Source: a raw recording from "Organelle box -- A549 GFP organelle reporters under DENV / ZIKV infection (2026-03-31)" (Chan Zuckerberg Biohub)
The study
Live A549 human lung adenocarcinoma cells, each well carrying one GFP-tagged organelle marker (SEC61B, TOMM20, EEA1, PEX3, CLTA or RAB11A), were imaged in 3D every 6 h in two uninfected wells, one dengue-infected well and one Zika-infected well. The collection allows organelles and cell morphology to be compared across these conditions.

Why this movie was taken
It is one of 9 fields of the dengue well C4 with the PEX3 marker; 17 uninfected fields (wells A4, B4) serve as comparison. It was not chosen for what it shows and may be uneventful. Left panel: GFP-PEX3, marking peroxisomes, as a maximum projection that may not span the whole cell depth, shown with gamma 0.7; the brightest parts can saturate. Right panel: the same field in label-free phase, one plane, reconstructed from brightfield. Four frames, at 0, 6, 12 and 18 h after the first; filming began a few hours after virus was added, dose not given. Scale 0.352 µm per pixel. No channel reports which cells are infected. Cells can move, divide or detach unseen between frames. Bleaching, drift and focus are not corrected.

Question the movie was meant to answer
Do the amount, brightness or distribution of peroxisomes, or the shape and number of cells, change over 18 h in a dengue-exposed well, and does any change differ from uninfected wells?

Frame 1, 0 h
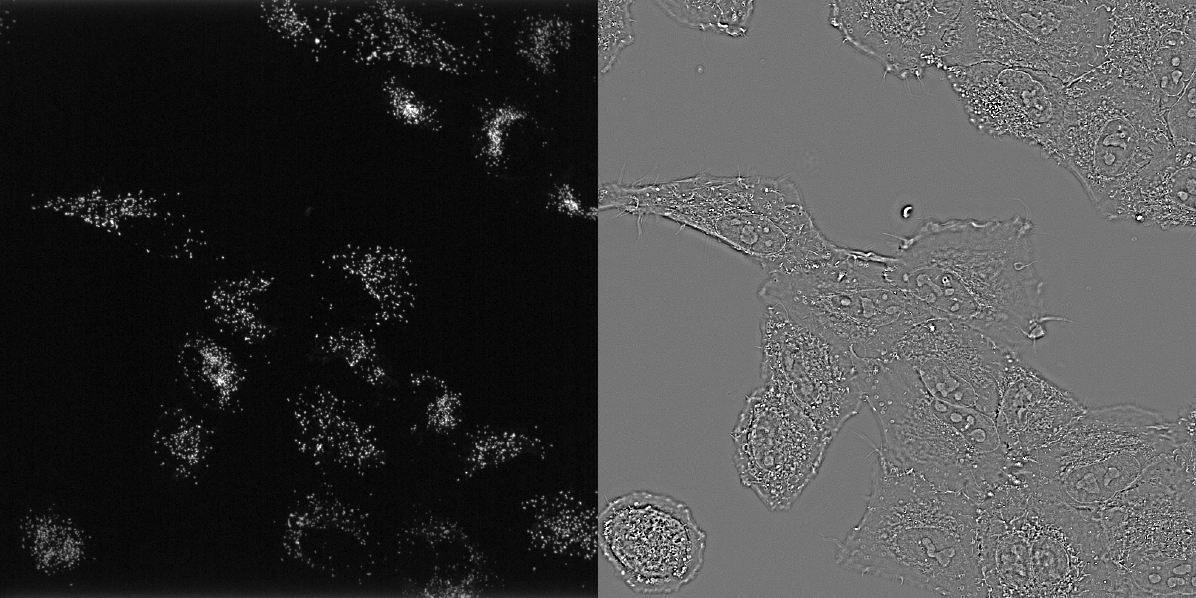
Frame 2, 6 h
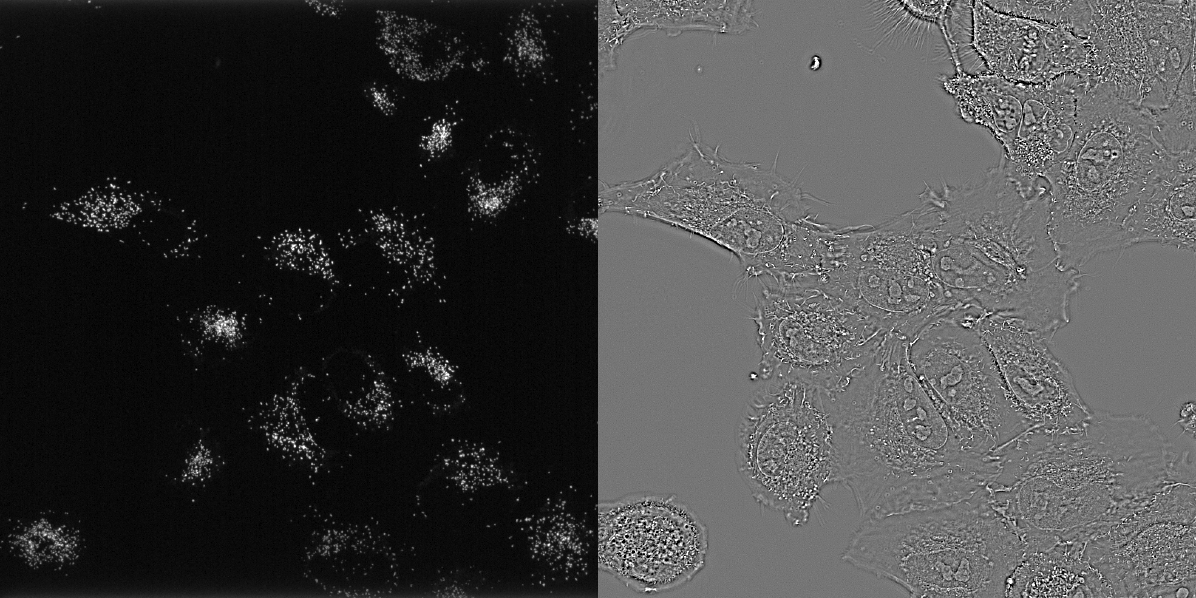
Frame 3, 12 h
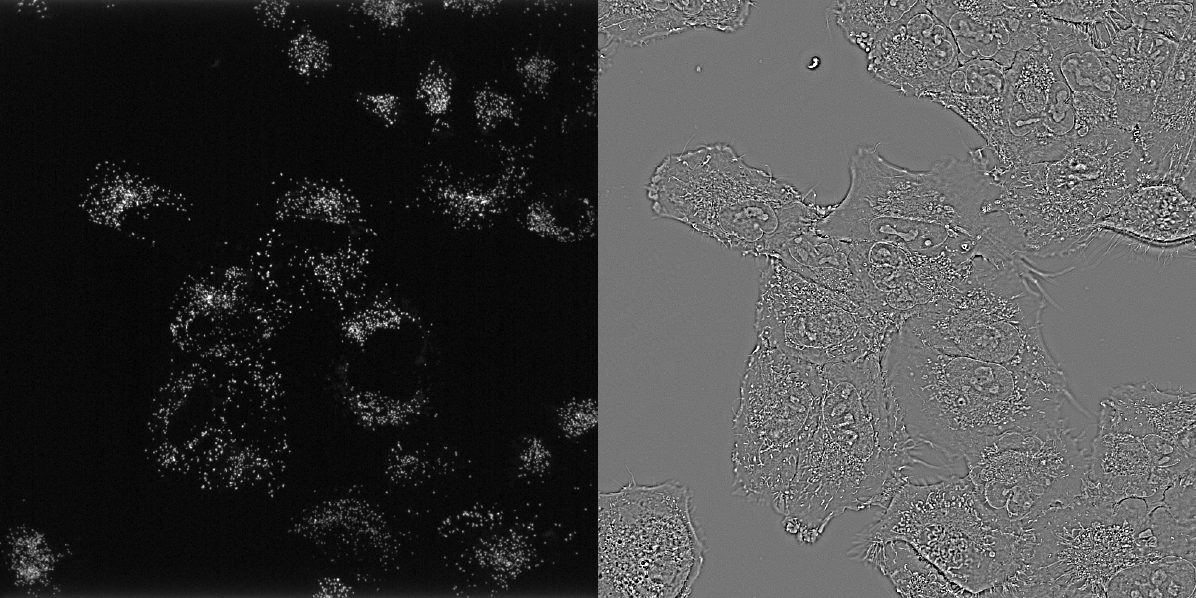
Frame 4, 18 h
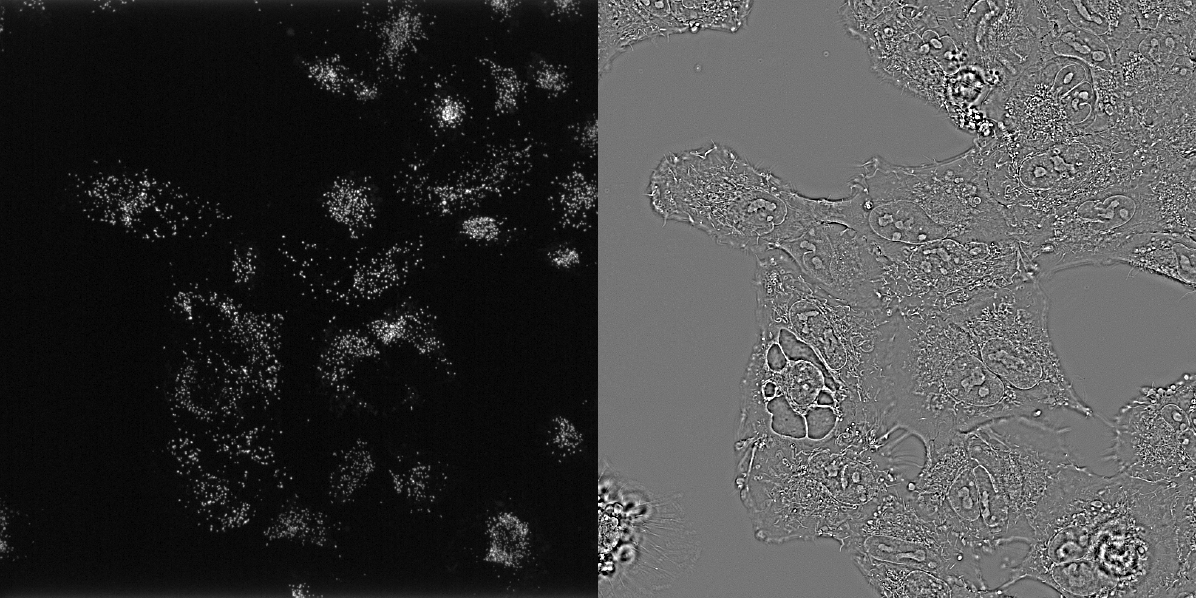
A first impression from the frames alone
Large clear vacuoles around a small nucleated-looking body that keeps its own collar of peroxisomes. Seen: smooth, clear vacuoles surround a central body with nucleolus-like spots, and PEX3 puncta lie between that body and the vacuoles. An adjacent nucleus curves along the vacuoles. Nothing comparable is visible there at 12 h, so the structure arose within 6 h. Known: Zika makes ER-derived vacuoles, and in entosis an inner cell sits in a vacuole beside a crescent-shaped outer nucleus. Inference: this is either one cell whose ER, endosomes or macropinosomes swelled, or a cell partly enclosed by its neighbour. The multi-chambered outline, crossed by cytoplasmic bridges, fits swelling somewhat better than the single vacuole of textbook entosis, but the bowed nucleus keeps enclosure open. Smaller vacuoles occur in an uninfected field, so dengue is not established.

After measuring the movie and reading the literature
Clear vacuoles crowd a nucleus in dengue-exposed cells
At the last time point, four cells in three dengue-exposed fields had clear compartments packed near the nucleus that were not seen there earlier, but one cell in three uninfected fields had similar, fainter ones throughout, and no infection marker exists, so a viral cause is untested.

What could not be tested comes first: whether these cells are infected, which membrane swelled, and whether the central body is enclosed in depth. No blind count was possible either, because my automatic detectors missed the vacuoles visible in this movie.

The structure itself is seen. At 18 h one cell at the left edge of the central island holds about seven smooth chambers around a nucleus-like body; at 12 h the same place holds three ordinary flat cells. The largest well-segmented chamber covers 171 um2. The body is about half the area of its neighbour's nucleus by hand-fitted ellipses (151 against 312 um2). The peroxisome collar is one-sided: 21 puncta per 100 um2 on the lower left, from 12 puncta, but 15 overall against 10 in ordinary cytoplasm.

The phase panel is a single plane, so projection cannot have made the chambers. The GFP panel is a maximum projection, so it can place puncta from above or below into the collar or over a chamber; 'between body and vacuoles' is therefore a projected position. Only four frames, 6 h apart, also mean that onset and cell identity are inferred.

I read it as one vacuolated cell (about 75%). The strip of cytoplasm with puncta lies outside the envelope line, three of four sampled chambers carry puncta while clear areas carry none, and three nuclei before and after need no added cell. DENV_8 shows at least nine chambers around an ordinary nucleus, and DENV_7 a cluster beside a nucleus, without an inner cell. Against this, the outer border is unresolved and the left lamella has few puncta, so partial enclosure stays at about 20%.

Across fields, new clusters were present at 18 h in 4 cells in 3 of 3 dengue fields, and in 0 of 3 uninfected fields (p = 0.05, criterion chosen after looking). Counting any multi-chambered cell gives 3 of 3 against 1 of 3 (p = 0.20). The uninfected2_0 cell overlaps the dengue cells in chamber size and, at 0 h, wall contrast, although it may be micronucleated; uninfected1_7 has isolated vacuoles. With one dengue well, a viral cause is about 40%.

The record reports none of this. The nearest opened paper reviews ER-derived vacuoles in Zika infection; A549 cells also vacuolate with a drug alone. At most, a dengue example in A549 cells is new. A blind count over all 26 PEX3 fields and the SEC61B and EEA1 wells, with an infection stain, would decide.

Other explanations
1) Cell-in-cell (entosis or partial enclosure), about 20%. For: rounded compact body, flattened neighbouring nucleus, few puncta in the outer lamella. Against: many walled chambers, bridges to the outside, and similar chambers without an inner cell in DENV_7 and DENV_8. The deciding z-stack was not available. 
2) Gaps of medium between retracting cells, about 4%. For: smooth interiors; no puncta over one of four chambers. Against: closed rounded walls; puncta over the other three, none in cell-free areas. 
3) Reconstruction or focus artefact, about 1%. Against: local, sharp, in several fields, neighbours in focus. 
4) Single-cell vacuolation from a non-viral cause (crowding, ageing medium, light, well effect, spontaneous), at least as likely as dengue. For: uninfected2_0 has a multi-chambered cell throughout (could also be micronuclei), uninfected1_7 has isolated vacuoles. Against: no new cluster arose in 3 uninfected fields.

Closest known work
Nearest opened: PMC6971992, a review that, citing Monel et al. 2017, says Zika produces extensive ER-derived cytoplasmic vacuoles and paraptosis-like death. Same: a flavivirus and large clear vacuoles. Differs: Zika; membrane source identified. Left as new, at most: such vacuoles arising within 6 h in a few A549 cells of a dengue-exposed well, with peroxisomes mapped. 
PMC5470047 (Monel 2017): tried, not available, so whether it tested dengue is unknown. 
PMC7508361 (opened): paraptosis-like vacuolization of human myoblasts by Zika. 
PMC8121593 (opened): dengue added to whole blood vacuolated 82.5% of mononuclear cells at 24 h against 24.1% in mock, linked to TNF-alpha; phagocytes, fixed smears, no virus release detected. 
PMC9640912 (opened): live ER reporter in dengue infection; no match for vacuole, dilated or A549. 
PMC5829438 (opened): dengue cytopathic effect in retinal epithelium; no match for vacuole. 
PMC9267113 (opened): a drug vacuolates A549 cells within 4 h by methuosis, without a virus. 
PMC10907354 and PMC7563411 (abstracts only): entosis with one large vacuole and a crescent outer nucleus. 
PMC8874546 and PMC6678468 (abstracts only): peroxisomes in dengue/Zika infection; no vacuoles mentioned.

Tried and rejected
An automatic dark-blob detector missed the known vacuoles in the main movie, so its positive control failed and its counts are not used. Flood fill leaked; a ridge-hole detector found only one of the main vacuoles. Frequency therefore rests on unblinded visual reading of six fields. The 'empty' box in a check gave 3.7 puncta per 100 um2; it overlaps the left-hand cell and was replaced by clear areas with 0. Seeded watershed failed for some chambers, including part of uninfected2_0. My first draft separated dengue from control chambers by 'high contrast'; a check shows overlap, so that claim was dropped. A folder of a movie that I had not opened (a check listing) was left unused.

